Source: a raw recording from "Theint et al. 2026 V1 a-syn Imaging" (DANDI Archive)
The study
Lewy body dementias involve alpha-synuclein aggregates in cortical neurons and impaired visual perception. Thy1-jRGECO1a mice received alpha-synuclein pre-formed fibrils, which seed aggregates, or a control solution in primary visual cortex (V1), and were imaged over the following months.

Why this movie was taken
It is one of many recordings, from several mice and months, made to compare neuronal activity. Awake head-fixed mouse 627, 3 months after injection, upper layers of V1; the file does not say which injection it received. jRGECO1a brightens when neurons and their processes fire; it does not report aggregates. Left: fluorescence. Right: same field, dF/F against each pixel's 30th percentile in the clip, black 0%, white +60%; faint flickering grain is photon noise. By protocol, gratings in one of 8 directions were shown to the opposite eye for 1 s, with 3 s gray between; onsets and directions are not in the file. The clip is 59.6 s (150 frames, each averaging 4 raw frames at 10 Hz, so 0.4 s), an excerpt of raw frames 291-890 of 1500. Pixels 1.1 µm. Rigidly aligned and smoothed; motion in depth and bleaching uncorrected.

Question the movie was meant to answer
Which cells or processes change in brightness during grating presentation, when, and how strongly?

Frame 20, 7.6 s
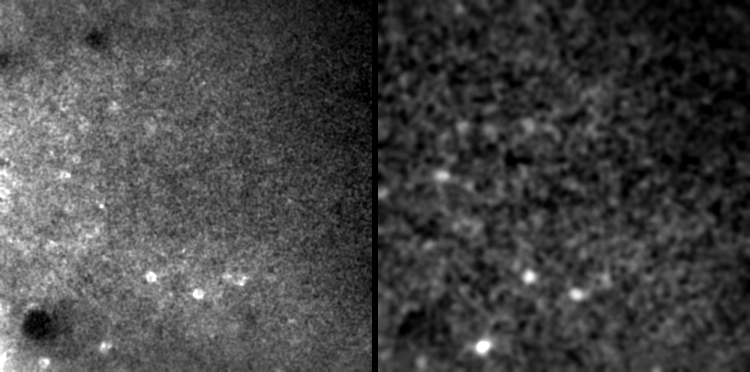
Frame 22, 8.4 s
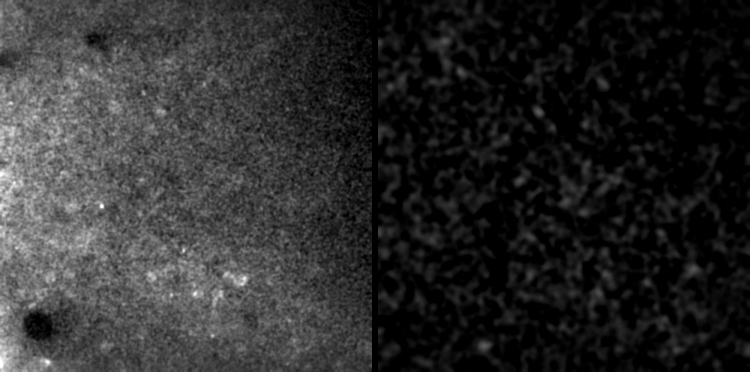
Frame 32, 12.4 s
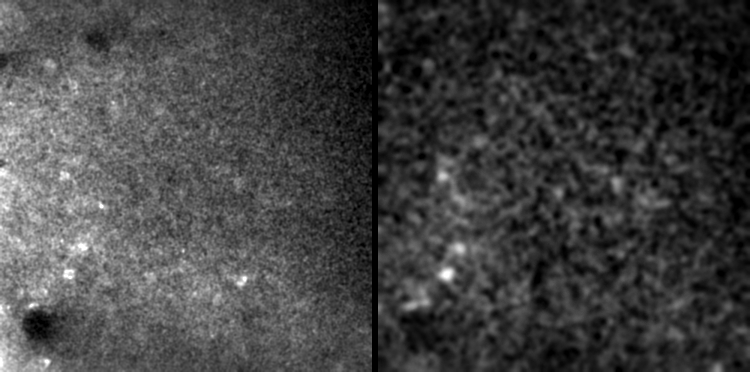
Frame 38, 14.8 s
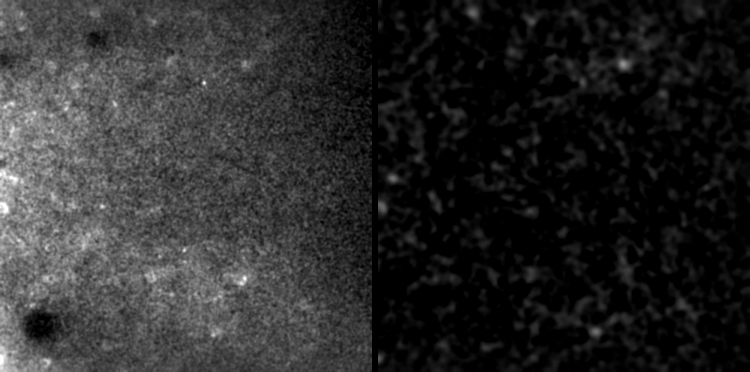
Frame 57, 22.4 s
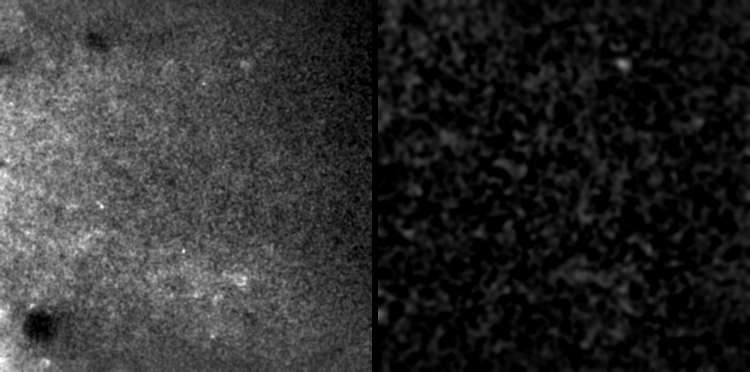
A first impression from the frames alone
Most strong somatic bursts fall in the opposite half of the 4 s cycle from the neuropil pulse. Seen: the neuropil pulses at 2.0, 6.0, 10.0 s and so on. Many large somatic events come about 1.2-2.8 s later: 7.6, 11.2-12.4, 15.6, 16.8, 19.2, 20.4, 23.6, 28.8, 35.6, 40.0, 43.6, 44.8, 52.4 and 55.6 s. The summary said the 43.6 and 55.6 s events keep no simple cycle, but both fall 1.6 s after a pulse, as do 7.6, 11.6, 15.6, 23.6 and 35.6 s. The distant soma and a few others keep the pulse phase. Inference: the cycle may have two separate response windows, such as onset and offset, or an early population input followed by later sparse firing. The pulse might even be non-neural (screen light or a reflexive movement), with the later window being the true grating response. Exceptions exist (1.2, 22.8, 36.8 and 58.8 s), and the events were picked by eye.

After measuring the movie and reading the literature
Cell bursts lean toward the post-pulse half-cycle
In one recording of mouse visual cortex, 117 of 189 bright cell bursts peaked 1.2-2.8 seconds after a whole-image pulse that recurs every 4 seconds, but burst start times did not show this clearly, none of five other recordings showed it, and about 60% of the pulse in this recording is an even glow rather than a rise in proportion to local brightness.

Three things limit this finding. Grating times are not logged, so no event can be tied to a stimulus; event onsets do not show the bias; and 0 of 5 other movies repeat it.

In this field of superficial visual cortex, somata fire sparsely while the whole image pulses every 4 s. The pulse is firm, explaining 37% of frame-mean variance. Blind detection puts 117 of 189 somatic event peaks, and 24 of the 30 strongest, 1.2-2.8 s after it, where half are expected. Allowing for the choice of window, p is 0.017-0.035 depending on threshold, and at the lowest threshold 11 trials lean that way against 2. A soma-minus-ring measure agrees, and injected somata are recovered evenly, so the pulse does not hide events. The lean is real enough to report for this clip.

It is not a clean opposition. Only 55 of 100 onsets fall in the window, p=0.15, and their commonest bin is the pulse frame. The whole phase histogram is not significant. A bootstrap over sites just touches chance. The 21 of 59 sites that are individually locked prefer scattered phases, not two windows. Removing the hand-listed frames leaves 24 against 18 events, p=0.06.

Elsewhere the window holds 42-49% of events. In 3 of 5 movies, one from the same mouse a month later, event peaks are commonest at the pulse itself, the refutation the reader named.

The pulse is not simply neuropil. In the main clip about 60% (46-78%) is an even addition: a dark vessel and the vignetted corner rise by about 4-5 units, tissue by 6.6. The rest scales with brightness and may be neuropil. The additive share ranges from 21 to 78% across six movies. Screen light or diffuse out-of-focus fluorescence could supply it; neither was tested directly. After the pulse, gain dips about 4% and recovers at 2.0 s, when somata peak. Fine-structure contrast follows the same course, so a change of focus remains possible alongside neural suppression and recovery. The reader's guess that the pulse is partly non-neural is compatible with this; the two-window reading is not supported.

The nearest work opened, PMC4537103, already describes late V1 firing lasting about 2 s after gratings. What is left as new is a late lean in 1 of 6 movies. The source paper could not be opened. Frame averaging cannot create the delay, but an excerpt of 15 cycles can exaggerate it. Logged grating times and the full recording would decide. The practical lesson is caution in using whole-field brightness as a neural clock.

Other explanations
(1) Chance or selection of the window, about 20%. For: onsets p=0.15, whole-histogram test not significant, site bootstrap touches 50%, 0 of 5 repeats. Against: p=0.017-0.035 after scanning all windows; 11 of 13 decisive trials agree; soma-minus-ring agrees.

(2) Two response windows, early neuropil and late or offset somata, about 10%. For: a late response lasting about 2 s is published; 40% of the pulse is not additive. Against: no stimulus log, scattered site phases, no repeat.

(3) Focus or motion in depth making somata look late, about 10%. For: fine-structure gain runs from -5.3% at 0.4 s to +4.6% at 2.0 s after the pulse, sem 1.1, which parallels the somatic bias; depth motion is uncorrected. Against: lateral shift is about 0.1 px or less and single somata reach z 16.5, seen as compact spots in a check.

(4) Detector blinded by the pulse: rejected by injection.

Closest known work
Nearest: PMC4537103 (opened at passages). Grating flashes evoke an early response and a late reactivation in awake mouse V1, starting hundreds of ms later and lasting about 2 s. Same: awake V1, a late window of similar delay. Differs: known stimulus times, flashes, Fura-2 and patch clamp. Left as new: only a late lean of event peaks relative to a field-wide pulse, in 1 of 6 movies.
PMC5519560 (opened at passages): V1 neuropil responds to gratings more strongly and reliably than adjacent somata. Same: reliable field, variable somata. Differs: no antiphase in the passages read; about 60% of our main-clip pulse is additive.
PMC6181368 (opened at passages): Thy1-jRGECO1a half-decay 110-180 ms, so 1.2-2.8 s is unlikely to be indicator lag.
PMC7092962 (opened at passages): about half of superficial layer 2/3 cells respond to gratings; does not address phase.
PMC10849505 (not opened; abstract): activity when expected stimuli are omitted; a lead only.

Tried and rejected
Detector blinded at the pulse: no, injection recovery is even. Lateral motion: about 0.1 px or less. Duplicates and saturation: none and 0.04%. Indicator lag: too fast. Pulse as a purely proportional rise: rejected in the main clip. Post-pulse half as a dataset-wide rule: 0 of 5.

Processing: the picture is a two-dimensional image of one plane, so depth motion can mimic gain changes. Averaging four raw frames limits timing to 0.4 s but cannot create a 1.2-2.8 s delay. The clip is 600 of 1500 raw frames, 15 cycles, so excerpting could exaggerate or hide the bias; untested. Rigid alignment and fixed contrast cannot create a uniform additive pulse, though the display floor clips the darkest pixels.

